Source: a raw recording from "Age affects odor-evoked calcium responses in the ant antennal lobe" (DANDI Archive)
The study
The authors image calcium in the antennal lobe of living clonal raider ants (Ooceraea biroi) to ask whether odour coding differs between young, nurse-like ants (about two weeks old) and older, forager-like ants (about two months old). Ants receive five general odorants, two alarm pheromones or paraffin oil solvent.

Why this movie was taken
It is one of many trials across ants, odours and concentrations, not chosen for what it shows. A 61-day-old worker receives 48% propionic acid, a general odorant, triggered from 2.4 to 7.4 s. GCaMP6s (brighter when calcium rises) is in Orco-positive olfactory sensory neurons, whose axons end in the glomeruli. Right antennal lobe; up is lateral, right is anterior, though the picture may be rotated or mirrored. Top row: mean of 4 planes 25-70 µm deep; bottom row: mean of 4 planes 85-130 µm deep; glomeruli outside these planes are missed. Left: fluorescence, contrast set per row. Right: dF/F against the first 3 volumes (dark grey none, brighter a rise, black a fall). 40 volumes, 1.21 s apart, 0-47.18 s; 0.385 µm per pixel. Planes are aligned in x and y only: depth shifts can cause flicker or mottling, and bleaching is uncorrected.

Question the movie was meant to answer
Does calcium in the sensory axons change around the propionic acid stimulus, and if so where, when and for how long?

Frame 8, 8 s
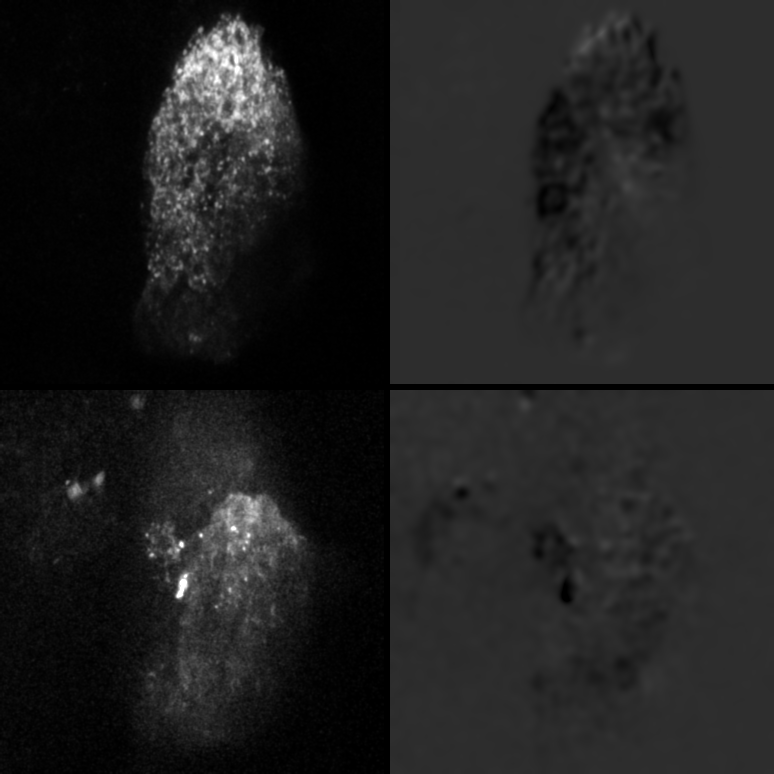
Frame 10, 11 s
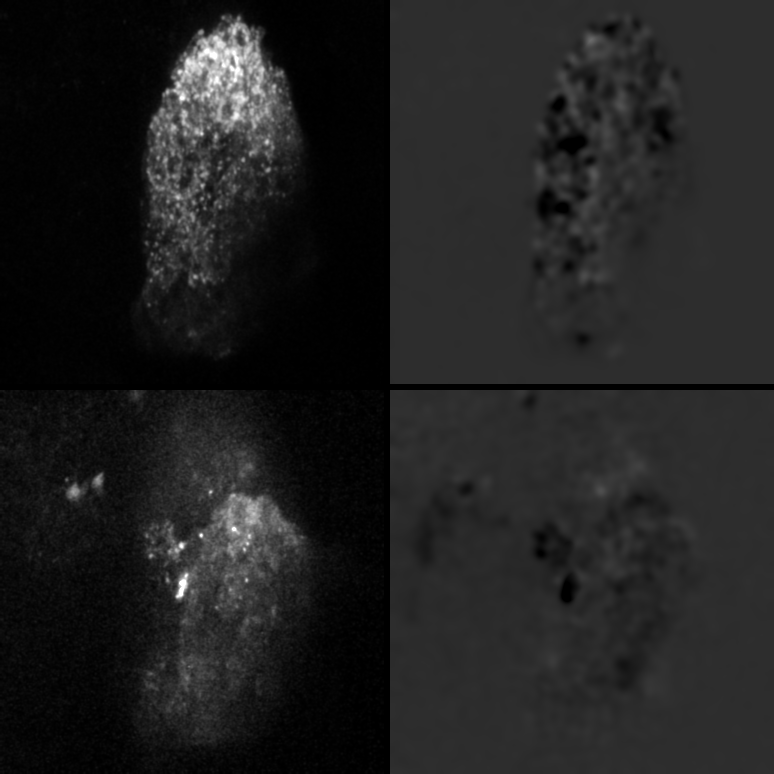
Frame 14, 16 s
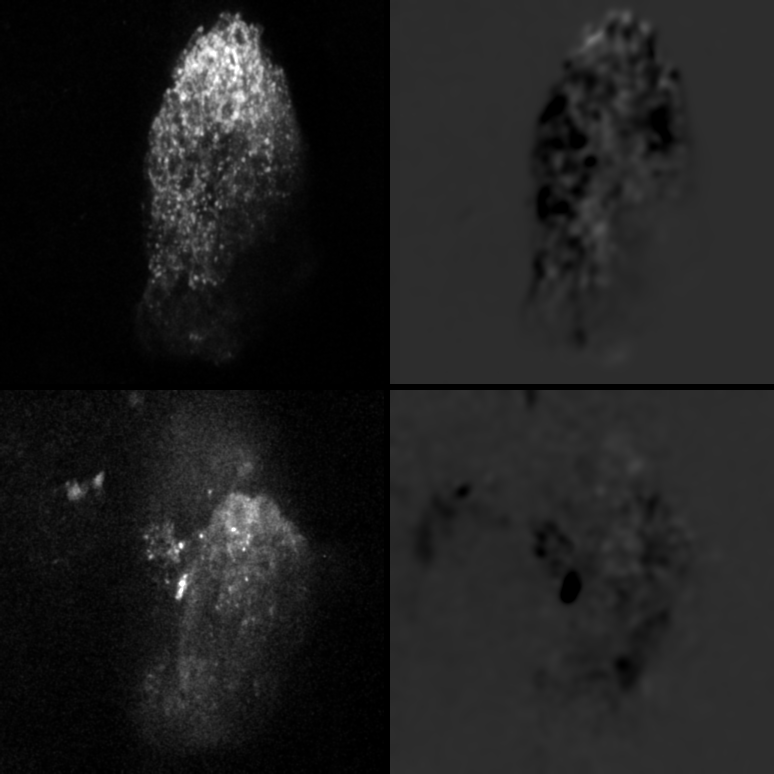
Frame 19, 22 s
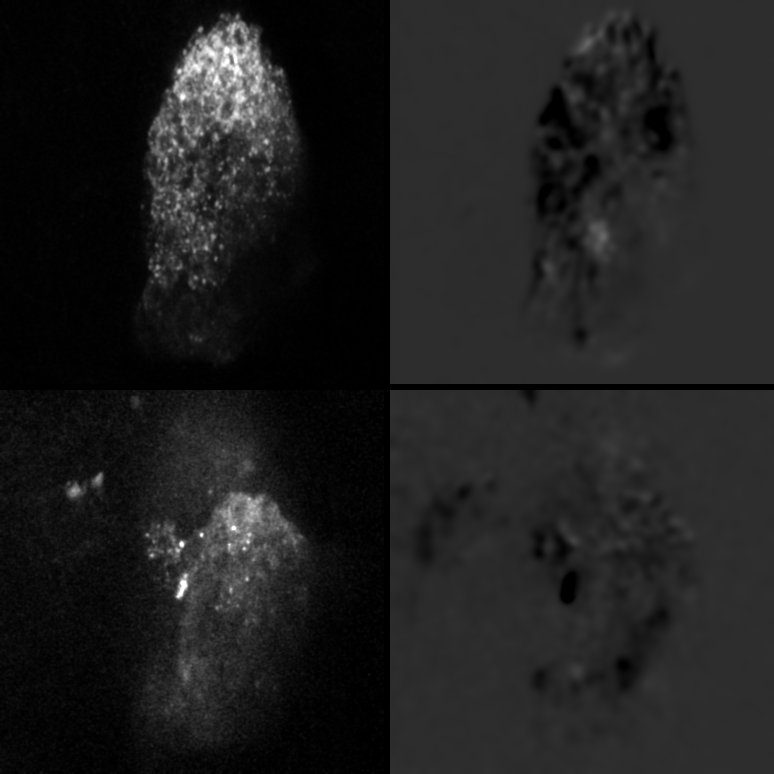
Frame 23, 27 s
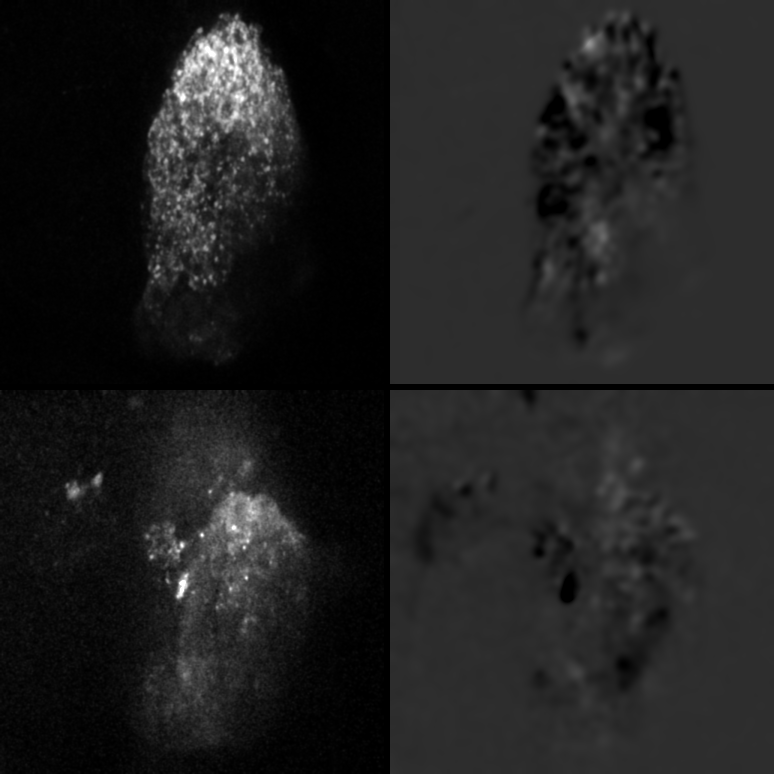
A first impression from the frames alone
Posterior axon terminals lose GCaMP6s signal late in the acid pulse and keep losing it for 40 s. Frames: a rounded loss is distinct by 7-8 s and never recovers. By the notes' measurements it deepens from about 20% below rest at 8 s to about half at 47 s. It becomes most compact at 42 and 45 s, when surrounding granules are back near their resting layout, whereas pure displacement should shrink it then. Notes: it recurs in another acid trial of this ant and is absent with solvent. Inference: prolonged suppression of tonically active axons sharing one receptor, so the acid would be read partly as a drop in ongoing signal. The unusual part is that the loss grows long after a 5 s pulse. That needs lingering acid, lasting adaptation, local bleaching or slow depth drift, so duration is the least secure part.

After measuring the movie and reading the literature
Acid odour dims one smell glomerulus past 40 s
In 2 of 2 trials of one ant given concentrated propionic acid, but not in its 1 solvent trial, one cluster of smell-nerve endings dimmed to about half its resting signal and stayed dim for the rest of the recording, which probably means that ongoing activity was silenced, although tissue movement has not been fully ruled out.

The two tests that would decide this, axial registration of the raw planes and a calcium-insensitive marker, could not be run on plane-averaged movies. What follows rests on 2 of 2 acid trials and 0 of 1 solvent trials in one ant.

Sensory axons sharing a receptor converge on one glomerulus. If they are active at rest, an odour can be signalled by a fall. The first reader saw such a fall at the posterior edge and feared drift.

The loss is in the pixels. A 9 µm patch falls 17% by frame 7, sits near 30% from frame 12 to 26, and reads 53% at the last frame, when the lobe is down 9%. Some decline precedes the odour. The brain moves in depth, so I compared volumes only when surrounding granules matched. The patch keeps 0.57 and its surround 0.83, with its own texture at 0.44 amplitude. It is the most extreme of 244 positions, a partly circular rank, since it was chosen for being dark.

The fairer test is the same place in this ant's second acid trial: 0.53 against 0.87, lowest of 264. In solvent, patch and surround both keep 0.84. Both acid trials begin with the patch brighter, relative to the lobe, than either ends, which speaks against bleaching.

Several measurements weaken this. The two acid trials pass through similar depth states, so they may share a drift. The solvent lobe lies 27 px away and matches less well. Texture inside the patch matches less well than outside, and texture amplitude fades in solvent too. Other positions fall in both acid trials, though less. The averaging of four planes 15 µm apart could turn a depth slide into a dark spot. I give that about 20%.

Beyond this ant, 1 of 2 others given acid has a clear matched loss, -0.47 under steady depth; the other, -0.30, is barely beyond ethanol's -0.25. Whether it is the same glomerulus is unknown.

The claim that the loss keeps growing should be dropped: the repeat levels off, and late values here swing with depth. That it lasts to the end of the recording is seen.

The favoured reading, about 65%, is lasting suppression of resting activity. The cause is untested: receptor closure, neighbouring neurons, presynaptic inhibition or lingering acid. The nearest opened paper reports negative propanoic acid responses in fly glomeruli during the stimulus. The source paper reports a very small negative deflection in two glomeruli of young ants. What remains new is the depth, the duration and the old ant.

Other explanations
Local depth slide or deformation, about 0.2. For: drift is obvious, the 9 µm patch is smaller than the 15 µm plane spacing, and both acid trials may follow the same drift. Against: texture-matched pairs, texture retained inside, solvent null, and a similar loss in a steadier ant. The bottom panel shows no gain at this place, but it is very dim there, so this is weak.
Bleaching or rundown from laser onset, about 0.05. For: early lobe-wide decline. Against: one patch, acid trials only, and a high start in both acid trials.
Acid changing GCaMP6s brightness by pH rather than by calcium, about 0.05. Against: vapour reaches the antenna and neighbours are spared; untested.
Other or mixed, about 0.05.
Mechanisms inside the favoured reading, all untested: acid closing a constitutively active receptor, inhibition between neurons in one sensillum, presynaptic inhibition in the lobe, or acid lingering at the antenna.

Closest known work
Nearest: PMC5960692 (opened), Drosophila: acetic and propanoic acid (1:200) induced negative calcium responses in some glomeruli during the stimulus, in a passage on ORN axons and PN dendrites. Same acid, same sign; here the animal is an ant, the dose is 48%, and the loss outlasts the stimulus by tens of seconds.
PMC11265976 (opened): same dataset and odour; a very small negative deflection in G2/G3 of young ants, smaller with age. Here the loss is about half, in 61-day ants.
PMC5676773 (opened): inhibitory odours reduce constitutive receptor activity, basal firing and GCaMP in Drosophila glomeruli. Same principle; other odours and species.
PMC6957311 (not opened; abstract): odour-evoked inhibition maps with a chloride sensor.
PMC13733831 (opened but only a 2,027-character text with no match; abstract opening): spontaneous OSN activity in the developing ant.
Left as new, if real: depth, duration and old-ant setting.

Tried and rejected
Whole-lobe dimming: about 9% against 53% at frame 40. Depth motion as the whole cause: reduced, not excluded, by texture matching and disc ranking; the same test gives no effect in solvent. Glomerulus out of view in solvent: a round outline is visible at the matched place, with a poorer match. Continuous 40 s deepening: not supported, as the repeat levels off. Recovering region in rec_16048552 (134,268: falls 0.66 log units, then returns): dropped as evidence for suppression, because anterior regions also darken with solvent and ethanol. rec_16047100: dropped, too close to ethanol. Onset near 7 s is not shown to be an offset effect; odour delivery delay is unknown.
Processing: rigid x-y alignment, averaging 4 planes spaced 15 µm and dF/F against 3 volumes can make false dark spots from depth motion. The dF/F panel is clipped at -25%, so I measured the fluorescence panel, which is 8-bit and inverted from the stated gamma. Averaging planes also dilutes a single-plane glomerulus, so 50% is not a calibrated value.

